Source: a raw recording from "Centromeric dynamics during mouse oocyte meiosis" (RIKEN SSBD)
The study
Confocal time-lapses of mouse oocytes in meiosis, dealing with SUMO, PIAS ligases, Sgo2 and PP2A at centromeres, and with centromeric cohesion.

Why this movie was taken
It is one of several recordings of oocytes expressing dominant-negative PIAS tethered to kinetochores, through a Rec8 fragment that is, by its name, either non-cleavable (nc) or cleavable. This oocyte has the nc form, mNeonGreen-PIAS(dn)-Rec8f(nc)-CENP-C. Left panel: fluorescence, a maximum projection of 10 planes 2.6 µm apart; green is mNeonGreen on the fusion, magenta is H2B-mCherry (chromosomes). Right panel: transmitted light, middle plane only. 0.119 µm per pixel, 30 µm field. 147 frames about 6.02 min apart, 0 to 879 min; the stage at the first frame is not recorded. Three frames are missing and black. Jumps of the whole field are probably the microscope re-centring. Images are smoothed, gamma 0.8, with one fixed contrast per channel, so a weak channel can show mostly background; bleaching is uncorrected. The recording was not chosen for what it shows and may be uneventful.

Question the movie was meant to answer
Where is the non-cleavable fusion over time, if it can be seen, and how do the chromosomes behave in an oocyte expressing it?

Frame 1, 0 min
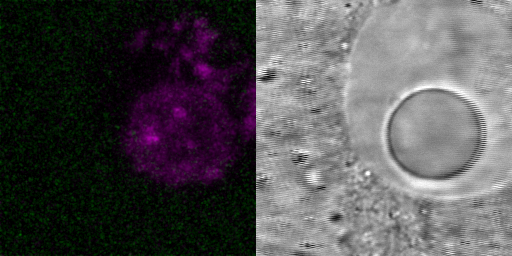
This is a fully grown mouse oocyte held at prophase of meiosis I. Its homologous chromosomes are already paired and recombined, and are joined as bivalents by cohesin containing Rec8. Normally, falling cAMP signalling lets Cdk1 break down the nucleus, chromosomes condense, and a spindle forms. Separase then cleaves Rec8 along the arms to part homologues, while Sgo2-PP2A protects centromeric Rec8 so that sisters stay together until meiosis II. SUMO ligases of the PIAS family may tune this centromeric machinery. The fusion uses CENP-C to bring dominant-negative PIAS to kinetochores, and its non-cleavable Rec8 linker should keep separase from releasing it.

The oocyte has not yet resumed meiosis: its germinal vesicle still has a smooth boundary that excludes the granular cytoplasm, and holds an intact, roughly 12 µm nucleolus. H2B-mCherry marks uncondensed chromatin, clumped in the nucleoplasm and around or over the nucleolus. The disc of signal matching the nucleolus could be a chromatin shell flattened by projection, or H2B inside it; the brighter patches are probably heterochromatin. mNeonGreen shows no clear kinetochore foci, only speckle, slightly denser over cytoplasm, which may be autofluorescence. The fusion is therefore absent, too dilute to see, or not yet concentrated at centromeres.

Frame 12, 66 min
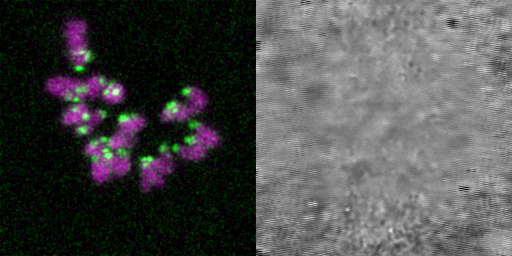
The oocyte has resumed meiosis: its nucleus has broken down and its chromatin has condensed into bivalents. By 12 min the nucleolus is no longer visible in the imaged plane and the nuclear border is fading. By 18 min that border is gone and the chromatin has contracted into a compact mass, which resolves into separate chromosomes by 54 min, presumably through Cdk1 and condensin activity.

The fusion is absent at 12 min, marks the first faint foci at 18 min and is close to its full display brightness by 24–30 min, so it is expressed and concentrates where kinetochores should be. An onset this fast, one frame after the nucleus opens, probably reflects a cytoplasmic pool gaining access, or CENP-C binding becoming permitted, more than gradual translation. A faint haze over the chromosome arms is strongest around 30 min and then weakens.

The bivalents then spread into an open arc, with many foci facing its interior. In mouse oocytes, a growing microtubule ball pushes chromosomes outward like this; here the spindle is unlabelled. Some curved bivalents carry foci at both ends, as expected for telocentric homologues still joined.

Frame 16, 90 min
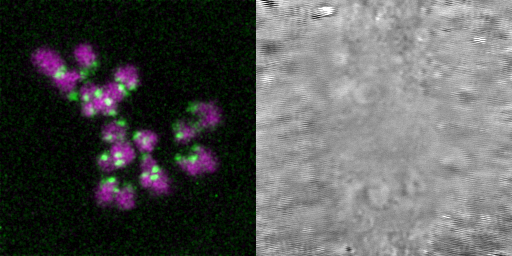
The oocyte is in early prometaphase I, and its bivalents are still being rearranged without yet congressing. They shift and turn by a micrometre or more between frames. The crowded limb of the arc loosens into more distinct chromosomes, while a smaller group on the far side stays apart. In other mouse oocytes, motors and unstable lateral microtubule contacts carry bivalents over the growing spindle at this stage, and stable end-on attachment comes hours later; that probably applies here.

The fusion remains in compact foci throughout, with no lasting loss or spread along the arms, so its targeting looks steady. Foci on the smaller group still face the arc's interior, but elsewhere many now lie over the chromosome bodies, as expected if bivalents are rotating. Some form doublets about 1 µm apart, possibly sister kinetochores, though projection could superimpose neighbours. One curved bivalent looks thinner in its middle by 90 min; tilt or stretching is likelier than homologue separation this early.

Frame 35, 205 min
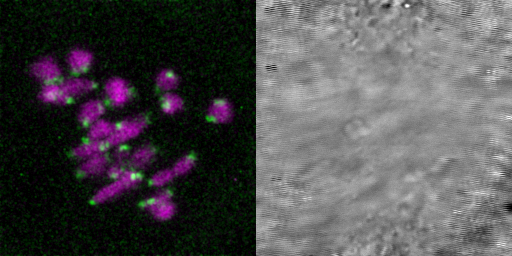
The spindle is probably becoming bipolar and starting to pull homologous kinetochores apart. Until about 144 min most bivalents stay compact and keep turning and changing neighbours. From 169 min some lengthen, with foci at opposite ends, and by 205 min two reach about 6 µm, roughly parallel to each other and to other elongated bivalents. Poleward pull resisted by arm cohesion and chiasmata would do this, and the continuous chromatin between the foci argues against homologue separation. Faint parallel streaks in transmitted light, near that same axis, may be the spindle.

Biorientation is incomplete. The stretched bivalents lie within a loose band running across the axis, but several rounded ones remain outside it, some with their foci close together, so those may be unattached, laterally attached or seen end-on.

The fusion still marks chromosome ends, though many foci look dimmer than at 90 min; bleaching or gradual loss could explain that. Its presence has not prevented bivalents from coming under tension.

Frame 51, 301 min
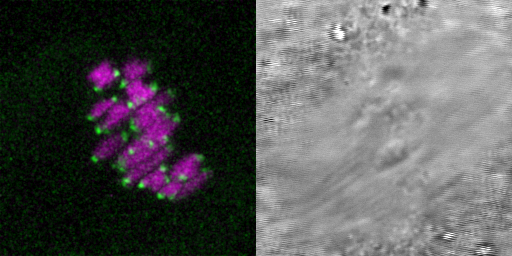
The oocyte is completing most of its congression, gathering scattered bivalents into a metaphase I-like plate. Up to 253 min a few bivalents still lie several micrometres off the band. The most distant is no longer isolated by 271 min, and by 283 min the last clear outlier has joined. Such fast, late gains suggest transport along spindle microtubules, probably by kinetochore or chromosome-arm motors, followed by end-on capture.

Most bivalents now lie side by side along one axis, with foci toward opposite poles and parallel streaks in transmitted light that fit a bipolar spindle. Bivalents look longest around 253–271 min and many are shorter by 301 min, so pull probably fluctuates; tilt or overlap could contribute. Biorientation may still be incomplete: a rounded bivalent at one end of the plate does not clearly face its foci poleward.

The fusion remains in crisp foci at chromosome ends without obvious further dimming, which weakens the idea of steady loss. It has not blocked congression, and no homologues have visibly separated.

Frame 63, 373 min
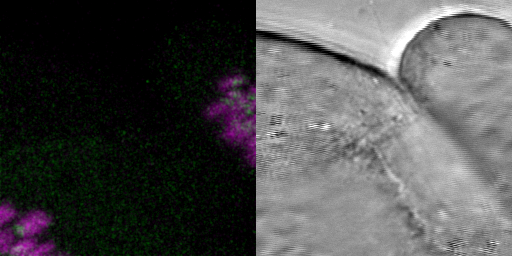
The oocyte has passed through anaphase I and is extruding a first polar body, so homologues can separate despite the non-cleavable fusion. Up to 349 min the plate keeps rearranging under tension as the cortex comes nearer along the spindle axis, consistent with the actin-driven spindle migration known in mouse oocytes. At 361 min two smaller chromosomes lie beyond the plate on the cortical side; they may be the first homologues to part, while many bivalents stay stretched.

Six minutes later, at 367 min, the bivalents have split into two sets about 22 µm apart, with fusion foci often at the leading, poleward ends. By 373 min the sets stand nearly 30 µm apart, one within a rounded cortical bulge and one deep in the oocyte. This abrupt split suggests anaphase-promoting complex activity freed separase to cut arm Rec8; the tethered Rec8 fragment evidently does not bridge homologues.

The fusion's foci lose about two fifths of their peak contrast between 361 and 367 min, yet its summed signal over both sets barely changes, so spreading, depth or motion blur fits better than release. The weaker patches at 373 min come from sets partly outside the field. At 367 min the cortical set is nearly whole, but its chromosomes overlap and the inner set is cut, so sister cohesion and equal segregation cannot be judged.

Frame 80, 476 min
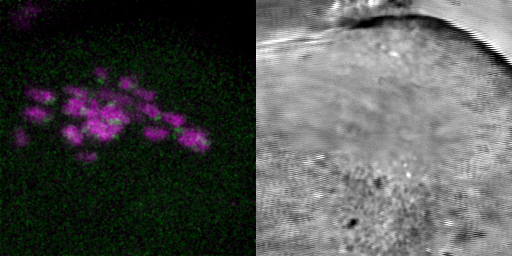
The oocyte has gone directly from anaphase I toward meiosis II, and its retained chromosomes are now dispersing. From 391 to 440 min they stay condensed in one compact mass about 10 µm long at the inner edge of a granule-free zone, probably the spindle remnant, without visibly decondensing. The fusion forms sharp foci mainly along the side facing away from the cortex, as expected if kinetochores led each chromosome to the inner pole. Its summed signal on the mass climbs until about 440 min, then falls by about half by 458 min as the mass opens. Separase should be inhibited again by then, so a passing gain in binding between the divisions is likelier than cleavage, though depth could contribute.

By 458 min the mass has stretched into a narrow band about 15 µm long, and by 476 min separate chromosomes spread over some 23 µm, with weaker fusion foci on several. Cdk1 reactivation and a new spindle could cause this as ordinary prometaphase II. Premature loss of sister cohesion is the alternative; overlap prevents a count that would distinguish dyads from single chromatids. Faint H2B-mCherry beyond the cortex is probably polar-body chromatin.

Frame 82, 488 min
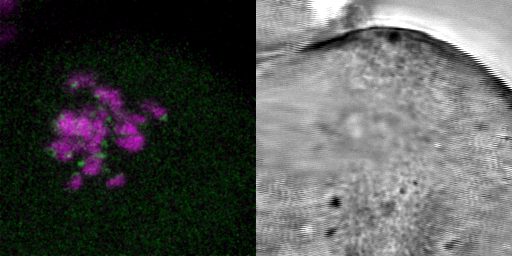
The retained chromosomes are still in a prometaphase II-like state, and the oocyte is regrouping them without yet forming a plate. Their spread shrinks from about 23 µm at 476 min to 21 µm at 482 min, then to a rounded cluster about 14 µm across by 488 min, with a few chromosomes still apart at its edges. Microtubule motors on a reorganising spindle could gather them, but rotation of the set toward the viewing axis would also shorten the projected band. Granular cytoplasm now fills part of the clear zone beneath the cortex, which fits either spindle reorganisation or a shifted imaging plane.

The fusion again forms small, crisp foci, some between chromosomes and others at their outer ends, so it remains at presumed centromeres. Its summed signal is steady from 476 to 488 min, so loss is not continuing, but it has not regained the brightness it had on the compact mass. The foci share no common direction, arguing against completed biorientation. Overlap still hides whether sisters are joined.

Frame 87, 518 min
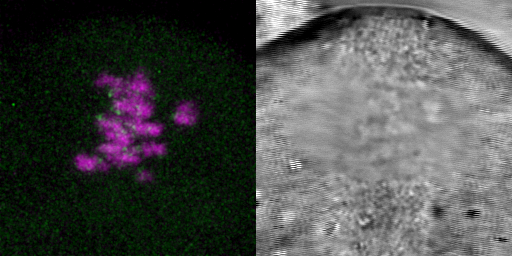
The oocyte is probably building a bipolar meiosis II spindle and drawing its chromosomes toward a plate. By 500 min the rounded cluster has become a loose stack of mostly elongated chromosomes lying roughly parallel to the cortex. By 518 min most form a band about 13 µm long, running inward from beneath the cortex. The granule-free zone and its faint streaks extend across this band, so the spindle probably lies parallel to the cortex, as in normal mouse metaphase II.

Alignment is incomplete and reversible: a chromosome off one side at 500 min is no longer isolated at 506 min, but at 512 min another body lies about 8 µm from the band's centre on the opposite side, with a clear gap of 2–3 µm, and by 518 min it has closed only part of that distance. Unstable attachment or a lost sister bond could explain it.

Fusion foci, weaker by 518 min but still present, often lie within the band. Dyads joined at centromeres with splayed arms could look like this. Band formation favours some surviving sister cohesion, but overlap prevents confirmation.

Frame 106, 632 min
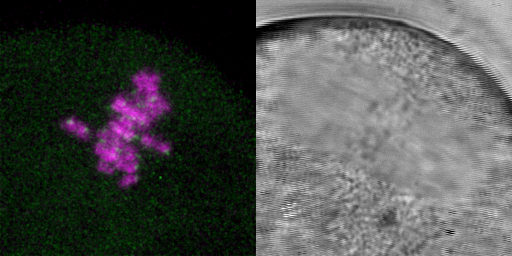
The oocyte is holding a bipolar meiosis II spindle, but not all its chromosomes settle at the equator. Streaked, granule-free zones now flank the chromosome band, strengthening the case for a spindle lying parallel to the cortex. The band and spindle axis tilt together, still roughly following the cortex. No two-way anaphase split occurs, as expected if Emi2 holds the oocyte in metaphase II.

The outlier seen at 518 min is gone by 524 min, when another is already clear of the opposite side. That side looks nearly clear by 596 min, but an elongated chromosome with two foci is well outside the band at 632 min. Unstable attachments or repeated error correction could cause this, and lost sister cohesion would favour both. At 578 min two small bodies lie along the spindle axis, about 3 µm apart, with single foci at their facing ends. These and other strays up to 614 min cover only 1–2.5 µm², about half or less of the larger strays' 4–6 µm². Two parted sister chromatids fit such a pair well, although small chromosomes or a splayed dyad could look similar.

The fusion still marks small, dim foci, some inside the band and some at its margins, so it remains at presumed centromeres. Band persistence alone does not establish sister cohesion.

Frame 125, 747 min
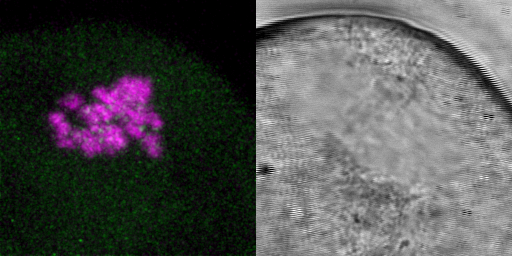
The oocyte is losing its meiosis II plate while apparently keeping its spindle. By 650 min chromosomes lie off both sides of the band, including a faint, thin one about 5 µm long. By 668 min the set spans some 18 µm, with outliers toward both presumed poles and a gap in the band. Most regroup by 686 min, but the cluster then opens around a gap, sheds another chromosome at 728 min and ends as a broad, irregular mass, its projected chromatin area up from about 70 µm² at 632 min to nearly 90 µm².

This repeated two-sided scatter is not a clean anaphase, and the chromosomes stay condensed. Single chromatids cannot biorient stably and would wander like this, so premature loss of sister cohesion is now more plausible; unstable attachments of intact dyads remain possible. Tilting could broaden the band, but the streaked clear zones largely keep their axis.

The fusion marks small foci at chromosome ends and around the gap at 710 min. Few look crisp by 747 min, but foci are hardly sparser over the chromosomes, so blur is likelier than loss.

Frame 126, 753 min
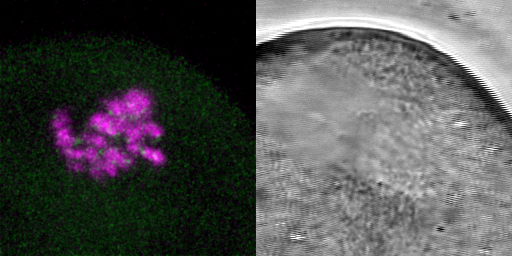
The oocyte is still in a disordered meiosis II state, and over these six minutes its chromosomes rearrange locally without realigning or separating into two sets. The chromosomes span much the same 13–14 µm as before. Those on one flank now line up as a curved limb about 6 µm long, and the cleft between them and the main cluster opens toward the cortex. The limb probably contains several chromosomes end to end, since its outline is knobbly. Continued movement on a spindle whose attachments do not hold could do this. The streaked, granule-free zone persists, so wholesale spindle collapse seems unlikely. A small rotation could also open the cleft in projection.

The fusion marks several small foci again, around the internal gaps and at the inner end of a chromosome on the opposite flank. This favours blur over lasting loss as the reason few were crisp at 747 min. Neighbours still overlap too much to distinguish dyads from single chromatids, so premature loss of sister cohesion remains plausible but unproven.

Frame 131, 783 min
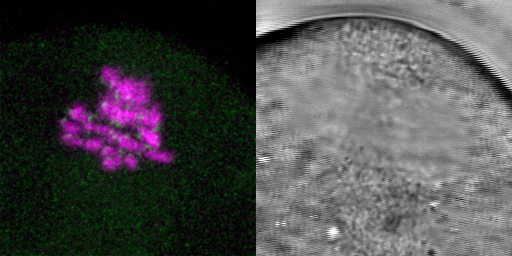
The oocyte still keeps a bipolar meiosis II spindle but cannot hold its chromosomes at the equator. The curved limb seen at 753 min breaks into a clump by 759 min and has largely merged with the main set by 765 min. From then on many elongated chromosomes lie in rough rows along the spindle axis, as if sorted along microtubule bundles, and streaked granule-free cytoplasm still flanks them.

Chromosomes then stray both ways: a pair trails off one flank at 771 min, and at 777 min a body about 3 µm long sits roughly 3 µm clear on the other. By 783 min none is isolated, though one projects from that second flank, probably the same body returning. Such quick reversals suggest unstable or one-sided attachment rather than anaphase. The stray covers about 4 µm², close to the larger strays seen earlier, so it need not be a single chromatid and does not by itself strengthen the case for lost sister cohesion.

The fusion persists as dim foci, mostly between the rows, so it remains at presumed centromeres.

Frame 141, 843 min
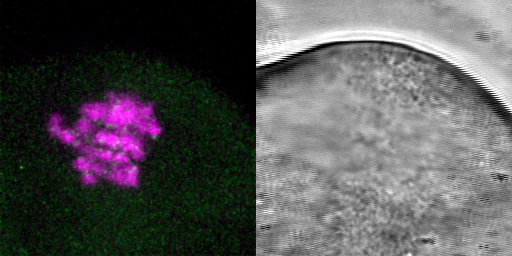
The oocyte's meiosis II chromosomes keep being pulled off the equator and recaptured, with no net progress toward a plate or anaphase. The set still spans about 13 µm, mostly in rough rows along the spindle axis. At 795 min one elongated chromosome extends poleward with a fusion focus at its outer tip, and at 801 min a body on the opposite flank also carries signal near its outer edge. Kinetochores leading outward fit one-sided, poleward pull better than passive drift. That second flank has drawn in by 813 min, while strays persist on the first, ending as a bent limb about 4 µm long, possibly two chromosomes end to end.

Streaked clear cytoplasm persists, more evident on one side at times, perhaps because the spindle tilts through the imaged plane. Single chromatids or unstably attached dyads could behave this way; paired foci about 1 µm apart at 813 min could be sisters or neighbours.

The fusion still forms crisp interior foci at 813 and 831 min, so the fainter ones at 843 min need not mean loss.

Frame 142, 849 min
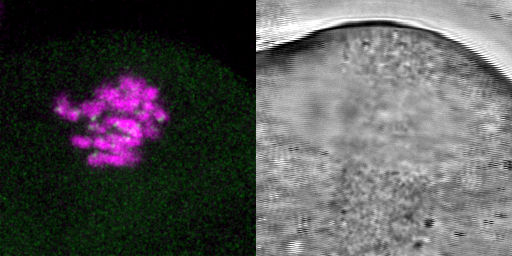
The oocyte still has some chromosomes held off the meiosis II equator, and in these six minutes they are neither recaptured nor carried on to a pole. The bent limb stays attached to one flank while the set again spans about 13 µm. Below it, chromosomes that were a clump now lie as separate rods along the spindle axis, probably as microtubules orient them. Two diffuse dark spots in the clear zone roughly match the outer and inner parts of the limb, so it probably lies within the spindle region rather than loose in the cytoplasm.

The fusion is clearer again, in interior clefts, at the outer edge of the opposite flank and at two sites about 2 µm apart on the limb. Telocentric chromosomes should carry their kinetochores at one end, so two separate foci favour two chromosomes or parted sister chromatids there, without telling which. Its reappearance supports blur or focus, not loss, for the dimness at 843 min.

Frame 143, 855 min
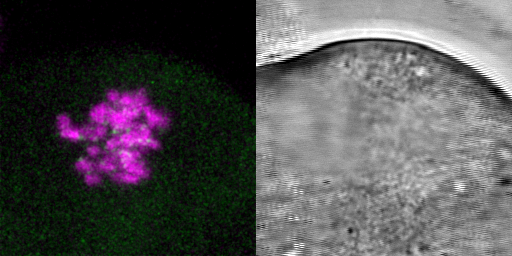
The oocyte remains stalled in its disordered meiosis II state: over these six minutes it neither recaptures the bent limb nor starts anaphase, but it loses some local chromosome order. The set still spans about 13 µm, and its shift together with the cortex is movement of the whole field. The deeper chromosomes, which lay as parallel rods at 849 min, now look like rounder, knobbly bodies with wider clefts between them, and a few project from the same flank as the limb. Loosening or turning of microtubule attachments could do this, though a small tilt would also foreshorten the rods. The limb keeps its bent shape beside smooth, granule-free cytoplasm, so a spindle probably persists; the opposite flank looks more granular, perhaps because the imaged plane has changed.

The fusion persists as dim foci, mainly in central clefts and where the limb meets the set. The two sites on the limb are no longer distinct, so they cannot settle whether it holds parted sisters or separate chromosomes.

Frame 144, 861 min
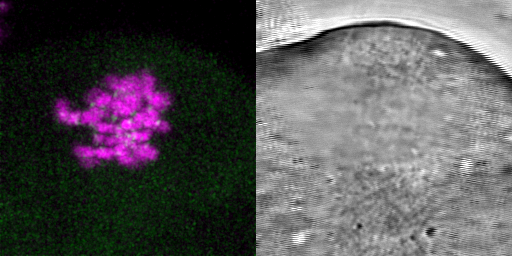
The oocyte regains the chromosome order it seemed to lose at 855 min, but still neither forms a tight metaphase II plate nor enters anaphase. The deeper chromosomes again lie as parallel rods along the spindle axis, and the deepest row runs about 10 µm, probably several chromosomes end to end. Such a quick return favours tilt or brief turning over lasting loss of attachments at 855 min. Smooth, granule-free cytoplasm now shows on both flanks, so the spindle probably remains bipolar. The bent limb is still not recaptured; only its inner end lies closer to the neighbouring chromosome.

The fusion marks small foci in the central clefts and between the deeper rods, so it persists at presumed centromeres. A small body projecting from the opposite flank has a focus at its inner end, which does not fit simple outward pull by its kinetochore, unless the focus belongs to a neighbour. Dyads and single chromatids remain indistinguishable.

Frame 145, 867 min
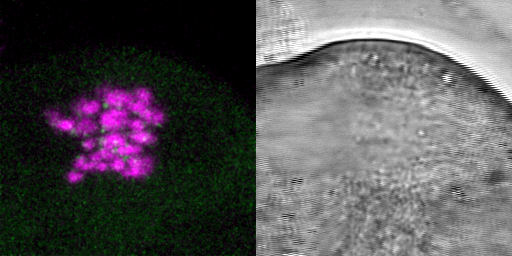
The oocyte stays in its disordered meiosis II state: it has neither recaptured its strays nor started anaphase. The parallel rods of 861 min again look like rounder, separate bodies with open clefts between them, while the smooth, faintly streaked cytoplasm is clearer on the limb's flank and the opposite flank looks granular. The same pairing appeared at 855 min and reversed at 861 min, so the spindle is probably rocking through the imaged plane more than its attachments are dissolving, although turning of individual chromosomes could add to it.

Some local movement is likely. The bent limb has straightened and now points outward, its tip fainter than its inner end, and a small body now projects from the deep corner of the same flank. One-sided poleward pull fits both, but neither shows a clear kinetochore focus leading.

The fusion marks several distinct foci in the central clefts, so it persists at presumed centromeres. Whether these chromosomes are dyads or single chromatids remains unresolved.

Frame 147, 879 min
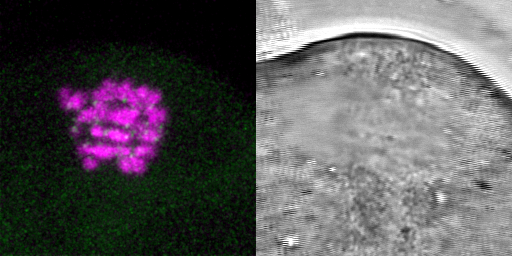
The oocyte ends the recording still condensed in meiosis II, with a probable bipolar spindle that orders its chromosomes but does not hold them in a plate. The deeper chromosomes again form parallel rows along the spindle axis, and smooth, streaked cytoplasm again flanks both sides. This repeats the 861 min pairing and strengthens the case for a rocking spindle. Some capture is probably real: the small body at the deep corner has drawn in by 1–2 µm, while the former limb is now a compact clump about 3 µm long, nearer the cortex but still outside the set.

The fusion marks small foci between the rows, near the clump's inner edge, and on a faint body off the same flank, possibly a single chromatid or a dyad seen dimly. It thus persists at presumed centromeres, having prevented neither congression nor anaphase I. Two recordings of oocytes with the cleavable fusion instead end with narrow meiosis II plates and almost no strays, so this disorder is not simply what injection and imaging do. Weakened sister cohesion would fit: mouse oocytes without Sgo2 also separate bivalents correctly in meiosis I (PMC5612927). Overlap still prevents a chromosome count, so unstable attachments of intact dyads are not excluded.

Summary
Cohesin containing Rec8 joins homologues until separase cuts it along the arms; protected centromeric Rec8 should then hold sisters together through metaphase II. This oocyte began at prophase I with an intact nucleus (0 min), which broke down by about 18 min as chromatin condensed. Bivalents spread into an arc by 66 min, stretched from about 169 min as poleward pull probably began, and largely congressed by 283–301 min. Anaphase I began around 361 min; by 367 min two sets stood about 22 µm apart, and the polar body was forming by 373 min. The retained chromosomes stayed condensed in one mass, dispersed by 458–476 min, and formed a band beneath the cortex by 518 min. Clear, streaked cytoplasm flanking this band suggests a bipolar meiosis II spindle. Chromosomes kept straying and returning, and from about 650 min the band became a broad, disordered set. Rows along the spindle axis appeared repeatedly until 879 min, without anaphase II. The fusion marked presumed centromeres almost throughout, with variable brightness.

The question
The movie answers this largely. The fusion is not distinguishable at 0 min, forms foci from 18 min, and marks bivalent ends facing opposite poles by 301 min. Its summed signal barely changes as homologues part (361–367 min), rises on the compact mass, falls by about half between 439 and 458 min, then holds steady as dim foci to 879 min. Two oocytes with the cleavable fusion also keep foci in meiosis II, so persistence alone does not show that the linker resisted separase. Chromosomes condense, congress and complete a visible anaphase I, so the fusion does not block these steps. In meiosis II they align incompletely and then scatter. Two other oocytes with the non-cleavable fusion scatter too, whereas the two cleavable-fusion oocytes that could be followed formed narrow plates with strays in at most 2% of late frames. The defect therefore probably goes with the non-cleavable form, though the sample is small and there is no untethered control.

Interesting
1. Meiosis II chromosomes stray and return, then lie in rows along the spindle axis (632–879 min). Stray bodies in this oocyte typically carry about 2.7% of the set's H2B-mCherry, against about 5.5% in the cleavable-fusion oocytes; a dyad should average 5% and a chromatid 2.5%. That favours premature loss of sister cohesion over unstable attachments of intact dyads, but chromosome size, depth and overlap weaken each single reading. Chromosome spreads with centromere counts, and cold-stable microtubule staining, would settle it.

2. Anaphase I came about 5.8 hours after nuclear breakdown, within roughly 80 minutes of the last clear outlier joining the plate. It was the earliest of six oocytes compared; the others took about 6.1–7.5 hours. Checkpoint signalling might be weak, but the difference is modest. In other work, early anaphase I alone did not part sisters early, whereas losing Mps1-dependent Sgo2 from centromeres did (PMC5612927). Imaging Mad2, securin and Sgo2 would test this.

3. Fusion foci appeared between 12 and 18 min, around nuclear breakdown, and five sibling oocytes show the same sequence whenever their nuclei open. A cytoplasmic pool may gain access, or CENP-C binding may become permitted; chromosome compaction could also concentrate faint signal. The onset is clear, the mechanism a guess. Test an NLS-tagged fusion, or Cdk1 inhibition that keeps the nucleus intact.

